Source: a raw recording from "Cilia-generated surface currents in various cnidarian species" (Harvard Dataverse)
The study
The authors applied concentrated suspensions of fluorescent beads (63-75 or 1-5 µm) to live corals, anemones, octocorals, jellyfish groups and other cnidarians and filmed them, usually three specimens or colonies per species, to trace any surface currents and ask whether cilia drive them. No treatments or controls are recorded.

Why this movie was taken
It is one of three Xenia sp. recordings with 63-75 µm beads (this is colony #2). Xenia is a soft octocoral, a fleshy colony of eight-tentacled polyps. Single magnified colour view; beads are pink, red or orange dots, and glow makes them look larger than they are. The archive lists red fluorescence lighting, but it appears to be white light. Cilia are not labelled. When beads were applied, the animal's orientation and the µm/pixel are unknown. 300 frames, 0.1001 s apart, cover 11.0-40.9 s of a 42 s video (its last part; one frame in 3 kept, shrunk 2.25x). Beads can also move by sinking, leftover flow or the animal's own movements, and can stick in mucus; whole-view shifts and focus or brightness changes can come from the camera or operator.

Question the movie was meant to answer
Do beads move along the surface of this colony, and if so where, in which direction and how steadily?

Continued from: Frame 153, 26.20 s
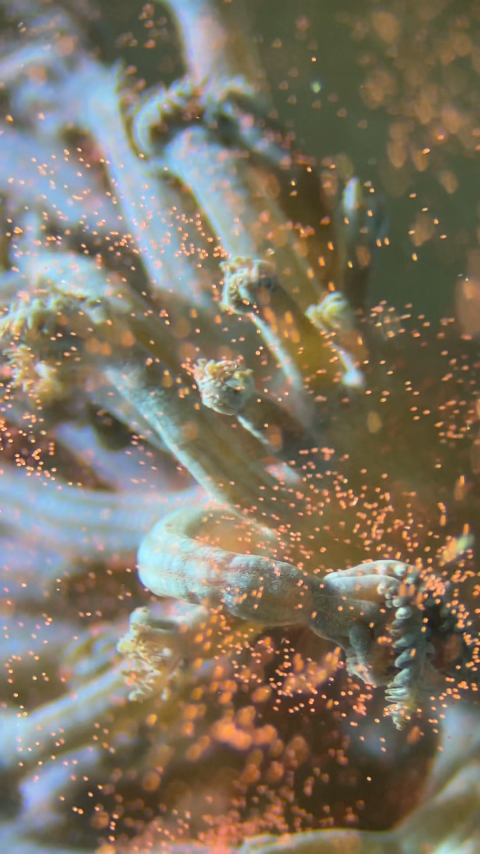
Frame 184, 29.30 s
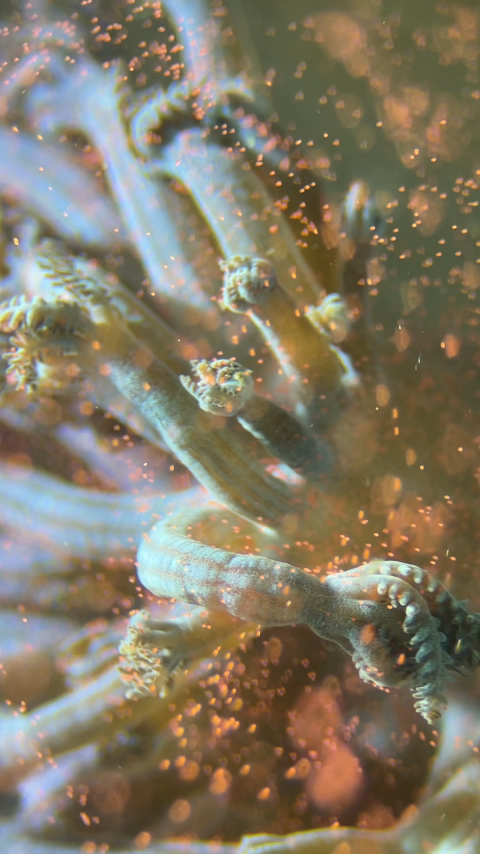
The nearest polyp keeps pulsing at its usual tempo. Its hanging tentacle lifts between 26.2 and about 27 s, stays gathered until 28.4 s, sweeps down at 28.5 s and hangs to about 29.1 s before lifting again. That sweep follows the last by about 2.8 s, so dosing left no obvious mark on the rhythm. The column stays extended. The small knobbed crown that snapped inward has reopened by about 28.5 s, with pinnules flaring.

Beads beside the upper columns now mostly rise past them, away from the dosing site, where before dosing they came in toward the colony and downward: injected momentum has reversed that flow. Above the nearest column, a loose stream of beads slides toward the tentacle bases between about 27 and 28 s, roughly a quarter of a column width per second, and meets others arriving from beyond the crown. They collect around the notch behind the crown. This is the nearest thing to movement along tissue so far, but it is brief, begins after the jets and overlies open water. Leftover roll-up explains it, and spreading tentacles could help: in X. umbellata, incoming water comes mainly from beneath the polyp and meets the aboral face (PMC12377810). At least two beads over the column keep their places, probably held by mucus. Ciliary transport remains undemonstrated.

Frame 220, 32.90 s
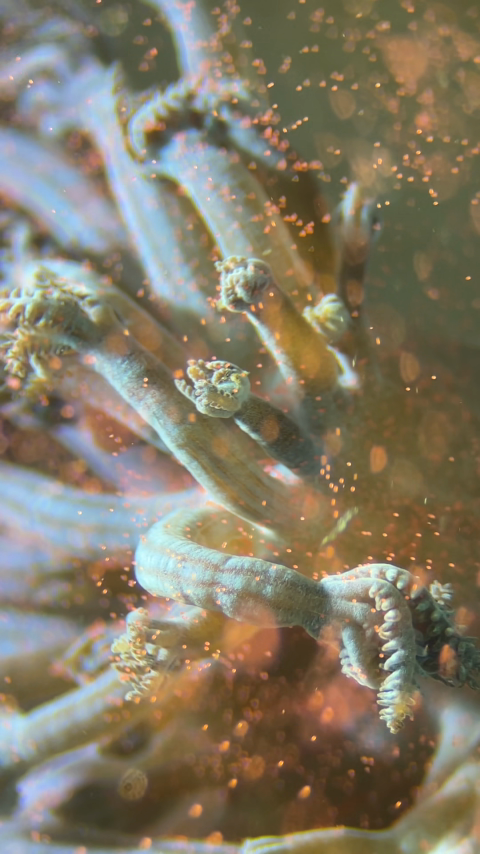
The nearest polyp completes another cycle after a longer wait. Its tentacle is back in the bundle by about 29.9 s, the crown stays gathered until 32.6 s, and the tentacle sweeps down at about 32.7 s and hangs at 32.9 s. The 4.2 s between sweeps is its longest interval so far, against 2.8 to 3.5 s before, so the rhythm varies; one long gap several seconds after the dose cannot be tied to it. The larger neighbour strokes separately at about 32.4 s. The column stays extended and the small crowns remain knobbed.

Beads beside the upper columns still rise, but at less than a third of their speed at 28 s, as expected of injected water losing momentum. Beads that had collected behind the crown lift off into the gap between polyps, and a pale rod-like particle drifts the same way at a steady pace. Beads below the column thin out. This shared rise fits a slow background current, not transport along tissue. Most beads that crowded the tentacle bases have gone, so they were mainly passing. A few on the column and tentacle bases hold position, leaving ciliary transport undemonstrated.

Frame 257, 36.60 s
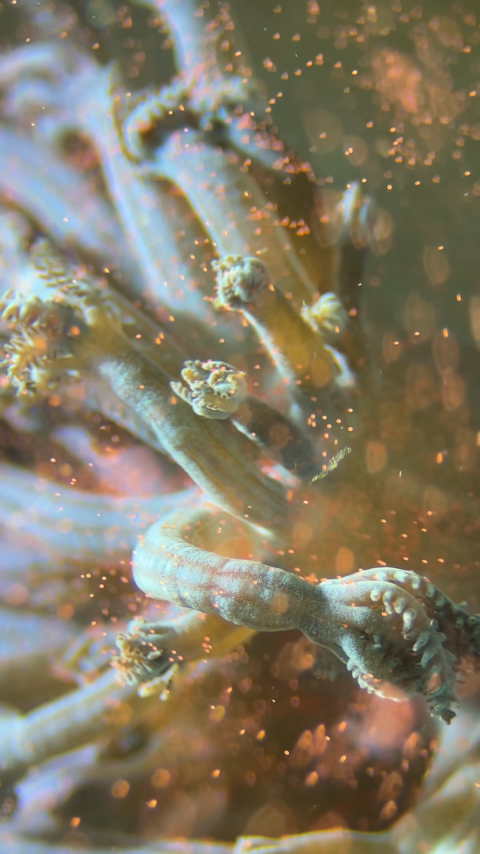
The nearest polyp keeps pulsing. Its tentacle lifts from about 33.3 s and is gathered with the others through 35.4 s; it sweeps down at 35.6 s, hangs to about 36.2 s, and is lifting again at 36.6 s. The sweep comes 2.9 s after the last, with the same brief hang and longer gathered phase as before dosing. The small polyp beneath its column snaps its crown into a tighter shape at about 35.7 s, almost with its neighbour; earlier it led by up to 0.9 s, so this near-coincidence does not show coupling. From 34.5 to about 36 s the whole view trembles, substrate included, so that is a knock or camera movement rather than a colony response.

A blurred bead clump drifts from below the crown up across the view of the column at a fairly even pace, and the rod-like particle also keeps rising. In the open water beside the upper columns the rise has slowed to a small fraction of its speed just after dosing. Shared drift at different depths fits a slow bulk current. Several beads on the column stay put, with no visible ciliary transport.

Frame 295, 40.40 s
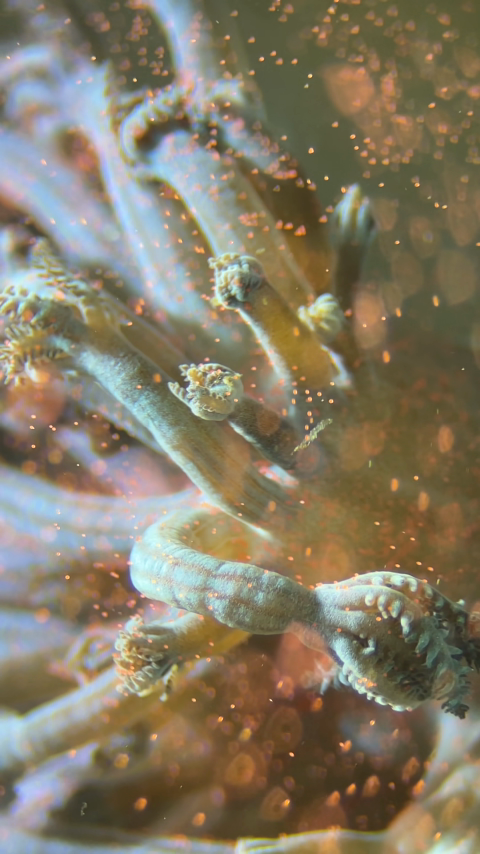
The nearest polyp completes another pulse, 3.3 s after the last. Its tentacle stays gathered until 38.8 s, sweeps down within about 0.2 s, hangs to about 39.6 s, and lifts more gradually to rejoin the bundle by 40.4 s. When the near tentacle hangs, the crown narrows and a blurred tentacle behind its base disappears, returning by 40.4 s; the same link is visible in earlier cycles, so that tentacle very probably belongs to this crown. Fast narrowing and slow spreading support hanging as the contracted phase. The small polyp beneath strokes at about 39.1 s. The knobbed crown that snapped inward at 15.3 and 26.0 s does so again at 37.3 s, so its movements now look like a slow rhythm of about 11 s, not a response to beads.

Beads beside the upper columns, including a distant cluster, now move almost straight sideways toward the colony, at about a third of their pre-dosing speed. Inflow has returned without clear sinking. Beads below the crown move in mixed directions, and the rod-like particle creeps inward and up, all without obvious jumps at the stroke. Beads on the column and crown base stay with the tissue, probably caught in mucus. Surface transport is not evident; weak or patchy ciliary flow remains possible.

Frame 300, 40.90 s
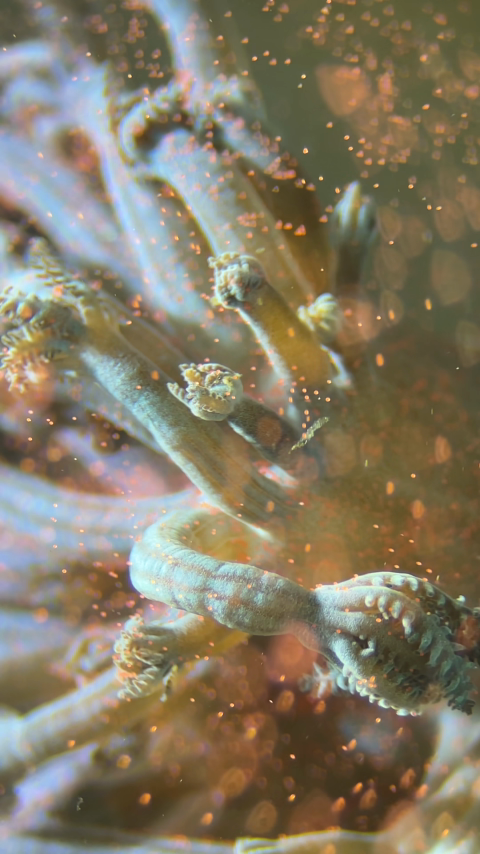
The nearest polyp is finishing its stroke, settling into the phase in which its tentacles are gathered side by side. Over this half second its column and crown base hold still, the pinnule-lined tentacle lifts only slightly, and the blurred tentacle behind the base edges outward. Most of the movement was therefore over by 40.4 s. That slow outward creep fits tentacles relaxing after a contraction, which further supports hanging as the contracted phase, though the mouth side stays hidden. The larger neighbour's crown shifts slightly meanwhile, while the small knobs stay bunched.

Beads on the tentacle bases and column stay with the tissue, probably held by mucus. Beads in the open water beside the upper columns drift slowly and almost straight sideways toward the colony, with no overall downward trend, so a weak bulk flow explains them better than sinking. At the movie's end, tentacle pulsing is well supported, but no steady bead transport along tissue is visible; ciliary flow is neither demonstrated nor excluded, since these large beads could miss a thin or weak current.

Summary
Each Xenia polyp is a soft, probably fluid-supported column with a crown of pinnule-bearing tentacles. In the nearest polyp, tentacle muscles probably drive a steady pulse while the column stays extended. Its near tentacle swept down at about 13.1, 16.1, 19.6, 22.7, 25.7, 28.5, 32.7, 35.6 and 38.9 s, 2.8-4.2 s apart (mean 3.2 s). Each sweep took 0.2-0.3 s and was held about half a second; the return was slower. The fast sweep, with the crown narrowing, is probably contraction and the gathered posture relaxation, although the mouth side is hidden. Other polyps stroked at other times, including one with a knobbed crown.

An applicator appeared at 23.4 s and released bead pulses from about 24.0 to 25.6 s. The nearest polyp showed no withdrawal: its crown was gathered at 24.1-25.5 s and contracted again by 25.8 s, on schedule. The radial distortions at 23.4 and 25.7 s were probably optical, from the tool crossing the water surface. Another colony in the series shows a similar one as the tool leaves. A tremble of the whole view from 34.5 s was a knock or camera movement. Over the movie the polyps also leaned slowly together, by about a third of a column width.

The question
The movie answers this only partly: beads clearly move near the colony, but no steady path along its tissue is visible. Before dosing (11.0-22.4 s), beads beside the upper columns come in toward the colony and somewhat downward at a fairly even pace, while sharp beads below the nearest crown mostly rise. From 24.0 to 25.6 s, fast spreading beads come from the applicator. At 26.7-34 s, beads beside the upper columns mostly rise, slowing several-fold. By 36.6-40.9 s they again move sideways toward the colony at about a third of the earlier speed. A brief stream above the nearest column runs toward the tentacle bases at 27-28 s, then lifts away. Beads resting on column and tentacle bases mostly move with the tissue, far more slowly than suspended ones, probably held in mucus. Leftover and bulk flow explain the motion without cilia. Weak, thin or hidden ciliary currents cannot be excluded with large beads and this view.

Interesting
1. Bead jets did not visibly disturb the nearest polyp's pulse: the sweeps around dosing came about 3 s apart. Its pacemaker may ignore brief jets. Confidence is moderate, because the sweep itself was hidden between 25.5 and 25.8 s and this is one dosing episode. The longest interval, 4.2 s, came later (28.5-32.7 s). Repeated bead-free and bead-laden jets at known phases would test this.

2. Polyps kept different tempos: about 3.2 s in the nearest, 5.8 s in its larger neighbour (11.4, 17.2 and 23.0 s), and about 11 s in one knobbed crown (15.3, 26.0 and 37.3 s). This suggests local pacemakers; knobbed polyps may be slow rather than inactive. I am fairly confident about the different timing, less so about its cause or the slowest rhythm, which rests on three events. Tracking many polyps and touching one could show whether signals spread.

3. Beads below the nearest crown showed no obvious jump at its strokes, yet slow inflow toward the colony was present before dosing and returned afterwards. In X. umbellata, pulsing sends out a jet and draws water in from beneath the polyp (PMC12377810), so the summed pulsing of many polyps could feed this inflow; leftover circulation could too. Confidence is low. Side-view flow tracking with small beads, before and after reversible muscle relaxation, could separate stroke-driven from ciliary flow.

